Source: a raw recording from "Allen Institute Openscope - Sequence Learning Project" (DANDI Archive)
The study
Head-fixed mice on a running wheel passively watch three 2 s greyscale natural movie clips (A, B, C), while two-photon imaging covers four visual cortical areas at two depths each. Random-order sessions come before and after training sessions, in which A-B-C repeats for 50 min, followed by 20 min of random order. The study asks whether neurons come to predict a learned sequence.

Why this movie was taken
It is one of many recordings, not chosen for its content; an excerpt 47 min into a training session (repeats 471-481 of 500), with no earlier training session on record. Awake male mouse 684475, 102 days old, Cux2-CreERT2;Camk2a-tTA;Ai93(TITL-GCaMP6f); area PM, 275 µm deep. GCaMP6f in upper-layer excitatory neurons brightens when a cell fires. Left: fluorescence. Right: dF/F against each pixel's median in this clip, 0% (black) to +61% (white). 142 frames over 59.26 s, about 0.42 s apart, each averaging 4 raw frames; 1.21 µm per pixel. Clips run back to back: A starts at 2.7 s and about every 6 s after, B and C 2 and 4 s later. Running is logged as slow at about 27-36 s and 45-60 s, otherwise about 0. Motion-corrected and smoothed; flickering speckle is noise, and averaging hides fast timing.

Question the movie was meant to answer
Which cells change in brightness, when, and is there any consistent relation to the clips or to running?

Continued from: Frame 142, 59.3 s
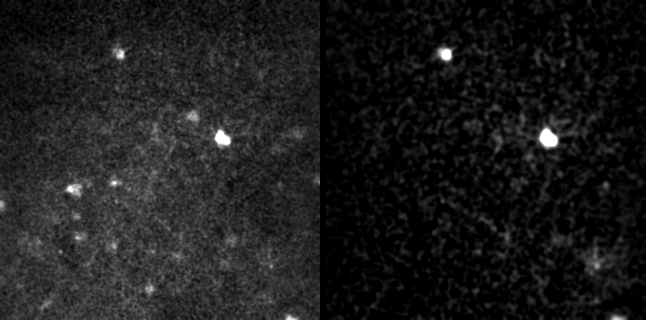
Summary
Upper-layer PM neurons fire in sparse, mostly serial bursts. Spikes admit calcium, GCaMP6f brightens, and the signal falls over about 0.5-2 s as calcium is cleared, with dendrites usually dimming before somata. Several cells fired together at 9.7 s, then separated into staggered bursts. Strong late-A bursts at one site came in four successive cycles (9.7-10.5, 16.0, 22.3, 28.2 s), weakened at 34.0 s and then stopped. A neighbouring cell, the upper C neuron, made the strongest later bursts (34.5-36, 53.0, 55.5, 58.4-59.3 s). One neuron filled its dendrites at 54.2 s. Near-silence recurred at rest (24.0, 40.3 s) and during running (31.9, 47.9 s).

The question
Yes for a few cells, which are dim or cut off by the field's margin. A small upper soma fired from late C to just after A onset in all ten cycles (15-48% dF/F, at most about 12% otherwise). A lower-margin cell fired 1.2-1.6 s into A, clearly in seven of ten cycles and weakly in three. A corner cell fired around the B-to-C change, clearly in eight of ten. For all three, shuffling phase within cycles did not reproduce the repeatability. A mid-B neuron (0.0, 5.9, 11.8, 29.8, 36.1 s) and the late-A site recur in timing but not in strength, as V1 neurons do across weeks of repeated movies (PMC8397750). Most bright bursts are not reliable.

Running neither started most bursts nor prevented silence, and the three locked cells fired in both states; a modest gain effect remains possible. In PM, running is often associated with lower activity (PMC8967903).

Learned prediction is not shown. In a random-order recording of this field a day earlier, before training, the lower-margin cell fired in all six complete A clips, whatever preceded them, and in none of 23 other presentations. Its late-A response therefore does not need the trained sequence. The mouse ran fast in that recording.

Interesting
1. The small upper soma starts over half a second before A in most cycles, so drive by late C is simplest, with anticipation of A possible. Confidence is high for the locking, low for the cause. The cell was not recovered clearly in the other recordings checked; tracing it through this session's random-order block would decide.

2. The upper C neuron started bursts in late A at 34.5, 52.5 and 58.4 s, all with running logged, yet answered none of the six A clips in the random-order recording, where it favoured early C (strong in seven of ten) and sometimes B. It could anticipate B or follow internal state. Confidence is low: three of ten cycles. All 500 repeats, sorted by running and compared with random order, would test it.

3. Somatic bursts sometimes fill dendrites (10.9, 22.3, 54.2 s), whereas other strong bursts show little process signal. Burst size, dendritic inhibition or simply the imaging plane could decide this. Confidence is moderate for dendritic calcium, low for its control. Fast volumetric imaging, then silencing dendrite-targeting interneurons, would test it.

